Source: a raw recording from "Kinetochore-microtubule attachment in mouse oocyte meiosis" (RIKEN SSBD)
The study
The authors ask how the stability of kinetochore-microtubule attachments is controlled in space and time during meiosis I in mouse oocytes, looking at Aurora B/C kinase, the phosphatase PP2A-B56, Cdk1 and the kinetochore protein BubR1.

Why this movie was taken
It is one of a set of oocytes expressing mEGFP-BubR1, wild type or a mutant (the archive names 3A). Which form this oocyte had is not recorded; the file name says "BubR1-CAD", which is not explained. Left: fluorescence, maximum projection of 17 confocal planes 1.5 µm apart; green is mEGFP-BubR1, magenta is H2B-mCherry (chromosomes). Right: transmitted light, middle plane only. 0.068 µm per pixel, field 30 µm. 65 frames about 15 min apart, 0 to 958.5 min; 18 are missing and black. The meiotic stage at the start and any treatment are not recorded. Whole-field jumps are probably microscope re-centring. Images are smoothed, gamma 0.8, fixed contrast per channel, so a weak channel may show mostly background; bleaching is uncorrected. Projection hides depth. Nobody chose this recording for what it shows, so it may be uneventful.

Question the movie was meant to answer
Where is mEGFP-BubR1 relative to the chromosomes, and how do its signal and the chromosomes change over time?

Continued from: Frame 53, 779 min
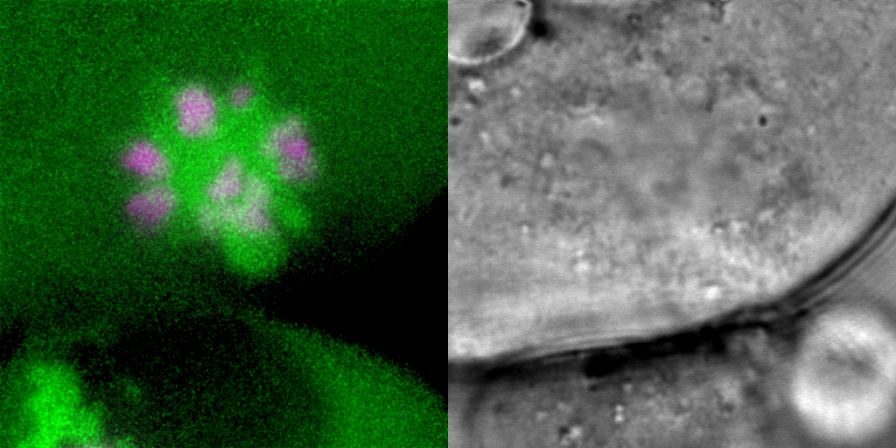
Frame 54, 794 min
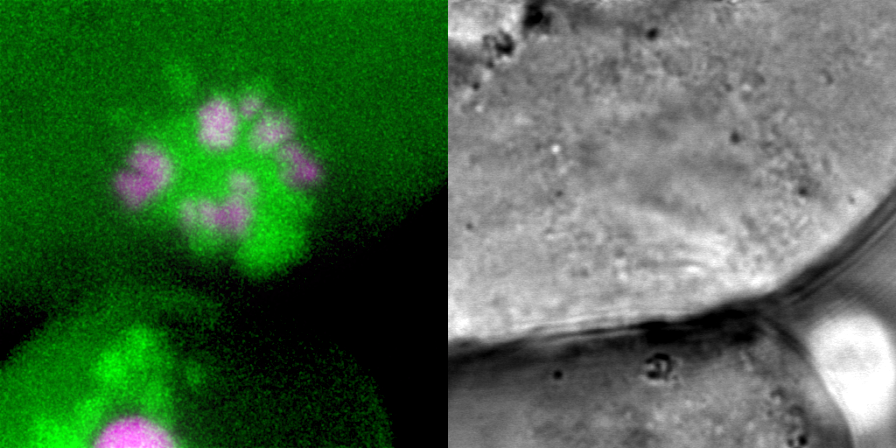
The followed chromosomes are regrouping in small steps without congressing to a plate, which still favours a spindle unable to align them. The two clumps facing away from the cortical lobe now appear as one bilobed body about 4 µm across, while the clump opposite has opened into two smaller groups. Weak or shifting attachments could cause this, though tilting could bring clumps into or out of overlap.

The mEGFP-BubR1 lobe toward the cell edge has grown from about 4 to 5 µm and remains chromosome-free. Fine curved streaks there in transmitted light may be spindle fibres, which would favour a microtubule-rich pole over simple organelle exclusion. Kinetochore pairs remain absent.

The neighbouring cell's chromatin is back in view, still smooth and compact beneath BubR1 lobes, so its loss at 779 min was displacement or turning. The cell's visible curvature suggests a diameter of roughly 35 µm, well below a typical oocyte's 70–80 µm, as a large polar body would have. This is weak evidence, because the outline is cropped, gives different values in other views, and the followed cell's own edge curved as tightly at 644 min.

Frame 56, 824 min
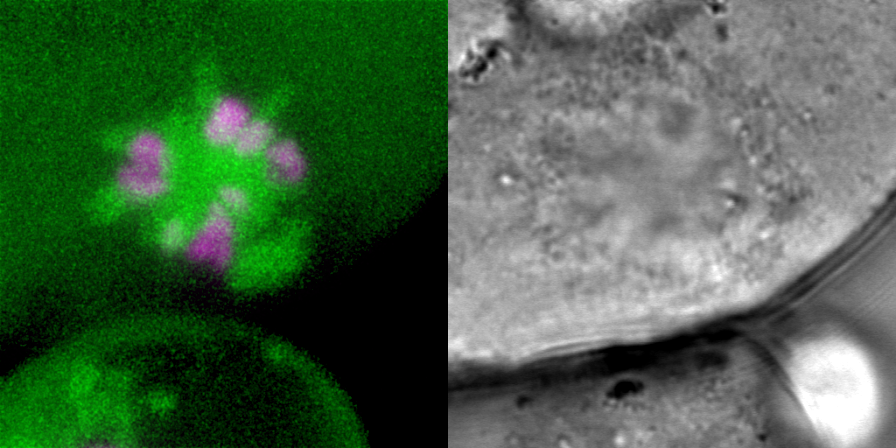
The followed cell is becoming more star-shaped around its chromosomes instead of forming a plate, which fits a multipolar or disorganised spindle better than a bipolar one. mEGFP-BubR1 now extends at least four short fingers between and beyond the clumps; one or two were already faint at 794 min. They may follow microtubule bundles reaching outward, although organelle-poor channels through the granular cytoplasm could look the same.

The cluster nearest the neighbouring cell changes most, mainly after 809 min. Its main mass becomes a wedge and moves roughly 2 µm outward, leaving paler bodies behind. Poleward pull or polar ejection could cause this, as could tilting. The BubR1 lobe beside it dims, and a narrow gap now separates it from the main zone. The fine streaks have gone while the lobe persists, which weakens the 794 min suggestion that they were spindle fibres.

The chromosomes still lack BubR1 kinetochore pairs. The neighbour's chromatin has nearly left the field, so its state cannot be judged.

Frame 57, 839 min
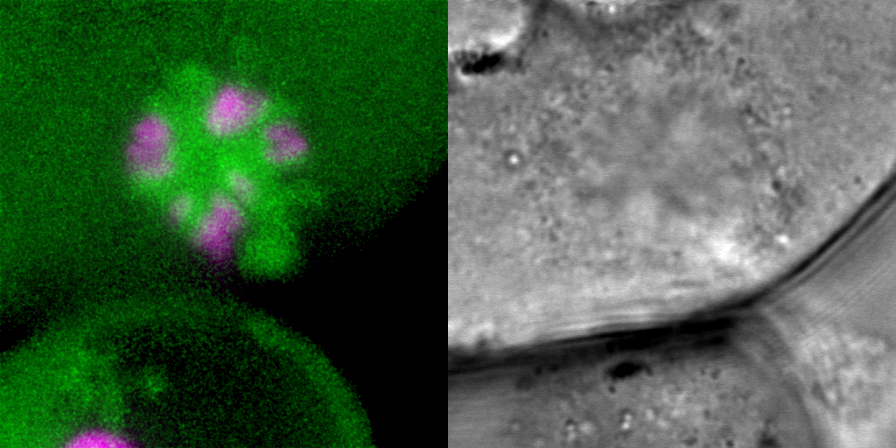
The followed cell has drawn its star-shaped BubR1 zone back into a rounder outline, so the fingers seen at 824 min were short-lived or have turned out of view. Those on the interior side have blunted into one broad lobe or vanished, while those beside the clump away from the cortical lobe have merged into a smoother edge. This weakens my reading of them as stable extra spindle poles; short-lived microtubule bundles or shifting organelle-poor cytoplasm fit better.

The chromosomes hold nearly the same pattern: four main clumps plus two paler bodies, moved together by about 1 µm. The cortex-facing wedge therefore has not kept travelling outward, and no plate is forming. The cortical lobe is again a ball about 4 µm across, now touching the main zone, so the gap was temporary.

BubR1 still marks no kinetochore pairs. The neighbour's chromatin re-enters, bright and smooth. Granular material replaces an unlabelled refractile body outside both cells, probably a fragment that moved or burst.

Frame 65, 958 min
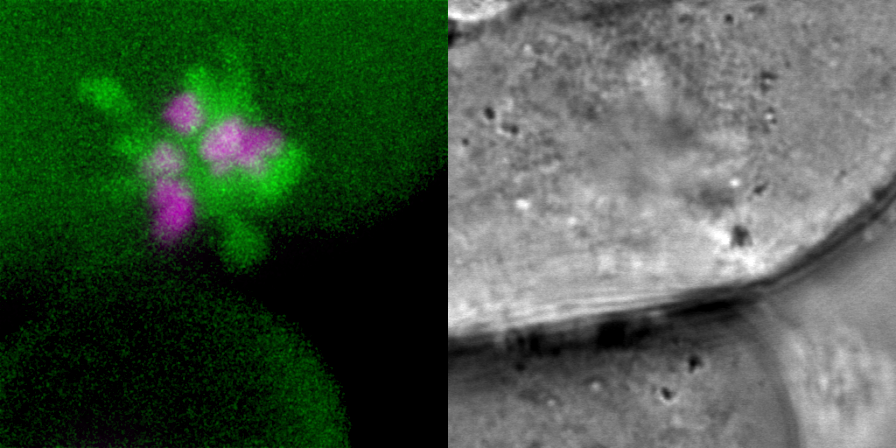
The followed cell still has not aligned its chromosomes as the recording ends, and its BubR1 zone is breaking up, which fits a disorganised spindle better than orderly meiosis II assembly. The group of clumps draws together gradually, from about 12 µm across at 839 min to about 10 µm by 914 min, and then stays near that size. By 958 min it forms a file of three bodies beside a bilobed mass about 5 µm long. Unbalanced microtubule forces probably drive this clustering, though tilting could contribute.

mEGFP-BubR1 is already more lobed by 869–884 min, with blunt arms beside the clumps, and breaks up further after 914 min. A 3 µm lobe and smaller patches lie outside the chromosomes at 944 min, and an arm ending in a patch reaches toward the interior by 958 min. The rounding at 839 min was therefore temporary. Unstable microtubule bundles or shifting organelle-poor cytoplasm could produce such pieces.

BubR1 surrounds the chromosomes without clear kinetochore pairs. Two of three other oocytes in this set aligned their chromosomes within a few hours of telophase I, whereas this one has not done so about seven hours after its chromosomes compacted. The neighbour's chromatin has left view, so it cannot show whether that cell is the division partner.

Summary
This oocyte began in prophase I arrest, with chromatin wrapped around its nucleolus. Its germinal vesicle broke down between 30 and 45 min, probably through Cdk1 activation, and mEGFP-BubR1 entered the nuclear space. The chromosomes condensed by 90 min and spread into a belt of roughly 17–20 bivalents by 180 min, probably on a growing spindle. They were still reshuffling at 300 min, as expected while kinetochores correct attachments: Aurora B/C loosens them and PP2A-B56 stabilises them. Between 404 and 494 min the oocyte most likely entered anaphase I. About 25 small two-lobed bodies, probably half-bivalents, then lay in a tighter group seen along the spindle. They compacted by 524–539 min with BubR1 on one face, like telophase in other oocytes of this set, and lay near the cortex by 584 min. Total H2B-mCherry then stayed at about half its 404 min level, far more than the slow bleaching explains. The separating sets and a furrow were not seen. From 644 min the mass loosened, and by 779 min clumps surrounded a BubR1 zone without forming a plate. By 914 min the clumps had drawn together and by 958 min the zone was fragmenting, which suggests a disorganised meiosis II spindle.

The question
The movie answers this partly. mEGFP-BubR1 is largely excluded from the nucleus at 0 min and fills it by 45 min. It then occupies the spindle region, between and around the chromosomes (180, 494 and 779 min). Weak specks at chromosome edges, commoner there than elsewhere from about 105 to 195 min and not by 255–285 min, are probably faint kinetochore signal. They never become consistent pairs and none are clear later, but projection and the diffuse pool could hide weak binding. At 524–539 min BubR1 lies mainly on one face of the compact chromosomes, probably in the central spindle; at 599 min it also forms a chromosome-free cortical pool, and by 958 min it has broken into lobes. The chromosomes go from nucleolar rim to belt, separated half-bivalents, compact mass and scattered clumps. Because the BubR1 form is unknown and microtubules are unlabelled, the movie cannot show how BubR1 affects attachment stability.

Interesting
First, BubR1 concentrates in the spindle region with only faint, early kinetochore signal, whereas other oocytes in this set show bright kinetochore spots in prometaphase. This form may bind kinetochores poorly, or a large diffuse pool may mask it. Weak kinetochore binding need not mean weak function: in meiosis I, BubR1 reportedly can stabilise attachments without being at kinetochores (reviewed in PMC7072534). I am fairly sure of the pattern, not its cause. Imaging wild-type and mutant BubR1 with kinetochore, tubulin and membrane markers, plus free mEGFP, would test this.

Second, the compact mass reopens into clumps that never align, about seven hours after it formed, while two of three other oocytes formed a plate. This most likely reflects a failed meiosis II spindle; errors carried over from meiosis I could contribute. Confidence in the lack of a plate is moderate, because the view turns; confidence in the cause is low. Chromosome spreads and tracked kinetochores with labelled tubulin would distinguish these.

Third, the neighbouring BubR1-expressing cell keeps compact chromatin while the followed chromosomes scatter. Halved H2B signal and direct contact make it a likely division partner. If so, the polar body is large, as happens when the anaphase spindle stays away from the cortex or fails to push into it (PMC6168559). Another oocyte is still possible; confidence is moderate to low. Whole-cell imaging with a membrane marker through anaphase would settle its origin.

